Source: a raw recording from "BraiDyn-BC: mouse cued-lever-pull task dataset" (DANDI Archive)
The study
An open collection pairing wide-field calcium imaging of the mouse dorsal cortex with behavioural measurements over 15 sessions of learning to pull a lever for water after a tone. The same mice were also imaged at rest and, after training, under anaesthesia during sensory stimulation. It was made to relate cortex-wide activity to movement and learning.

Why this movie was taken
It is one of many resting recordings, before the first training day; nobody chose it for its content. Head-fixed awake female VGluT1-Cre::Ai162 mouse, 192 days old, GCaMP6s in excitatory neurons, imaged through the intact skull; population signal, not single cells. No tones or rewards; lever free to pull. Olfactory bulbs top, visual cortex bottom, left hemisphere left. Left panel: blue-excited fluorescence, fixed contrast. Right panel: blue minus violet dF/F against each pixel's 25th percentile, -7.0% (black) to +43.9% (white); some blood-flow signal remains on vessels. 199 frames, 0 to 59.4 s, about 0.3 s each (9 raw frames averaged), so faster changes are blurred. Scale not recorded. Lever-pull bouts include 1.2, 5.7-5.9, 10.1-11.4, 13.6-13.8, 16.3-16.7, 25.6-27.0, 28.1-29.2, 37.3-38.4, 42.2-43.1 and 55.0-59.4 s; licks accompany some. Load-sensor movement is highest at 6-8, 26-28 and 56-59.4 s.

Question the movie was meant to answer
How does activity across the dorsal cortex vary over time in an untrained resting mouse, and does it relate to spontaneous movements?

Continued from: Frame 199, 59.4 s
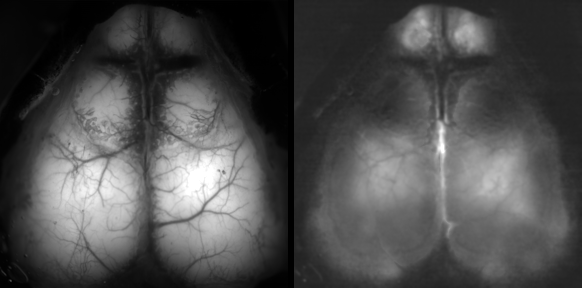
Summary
Excitatory neurons across the dorsal cortex share callosal, thalamic and probably arousal drive, so matching areas of the two hemispheres mostly rose and fell together. GCaMP6s reports this pooled activity slowly. From a quiet start, the cortex moved between three broad conditions. One was near-baseline quiet or suppression (0, 9.3, 35.7, 45.6 s). Another was a set of regional patterns: posterior cortex active with anterolateral frontal cortex low (7.5, 18.3 s), anterolateral frontal activity at pulls (13.6, 25.6 s), and paired medial frontal and lateral sensory sites, perhaps whisker motor and barrel cortex (40.2 s). The third was seven brief, widespread surges (9.9, 18.6, 21.0, 31.5, 34.2, 40.5, 54.9 s), mostly collapsing within about a second, some into deep troughs, plus smaller frontal bursts (1.2, 3.9, 51.0 s). Medial somatosensory cortex, probably hindlimb and trunk, responded for longer at 6.3-7.5, 26.4-27.9, 47.7-49.2 and 55.5-59.4 s, probably through limb feedback plus motor drive. The olfactory bulbs followed a partly separate course, perhaps set by breathing.

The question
Largely yes, as an association. Activity varies within fractions of a second, in both strength and regional pattern, and two links to movement stand out. Medial somatosensory cortex and the bulbs rose and fell with body movement: over 2 s bins their mean signal followed the load sensor closely (rank correlation about 0.8), while frontal cortex did not (near 0). Six of seven surges, and the smaller burst at 1.2 s, began within about 0.2 s of a recorded pull onset, far more than chance alignment would give. The link is not obligatory: the 34.2 s surge and the 3.9 s burst had no recorded pull, lick or strong movement, and several pulls (13.6, 33.0, 42.2 s) had no surge. Pulls had no fixed signature: frontal cortex led at 13.6 s, posterior cortex dominated by 17.1 s. One minute and 0.3 s averaging cannot show whether cortex or movement came first.

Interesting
First, the surges recruited different areas: frontal at 31.5 s, visual at 54.9 s, often favouring sites already active (40.5 s). They could be movement- or arousal-linked bursts, or interictal-like discharges that themselves move the limb. Such discharges occur in some GCaMP6 lines but were rare or absent in the VGluT1-Cre crosses tested, and typically spare visual cortex [PMC5604087]. Blue-excited fluorescence rose as much as the corrected signal, so I am confident the surges occurred, but not of their cause. The same mouse showed similar surges in training a week later, whereas two other resting mice had no one-frame rise in whole-cortex average above about 10%, against 13-26% here. Field-potential, pupil and face recording with unaveraged frames would help separate these.

Second, anterolateral frontal cortex fell to or below baseline while posterior or medial somatosensory cortex was active (7.5, 18.3, 57.0-59.4 s). This could be active inhibition during some movements or body states. The pattern is fairly secure, its neural origin less so, because blood flow may contribute. Recording frontal interneurons and spiking, with better blood correction, would test it.

Third, the bulbs rose with posterior cortex (18.3 s) and with body movement, dipped clearly in two surges (18.6, 31.5 s) but not at 21.0 or 40.5 s, and sank while frontal cortex rose (29.1 s). Sniffing is a plausible but unmeasured driver. A nasal airflow sensor and naris blockage could test it.

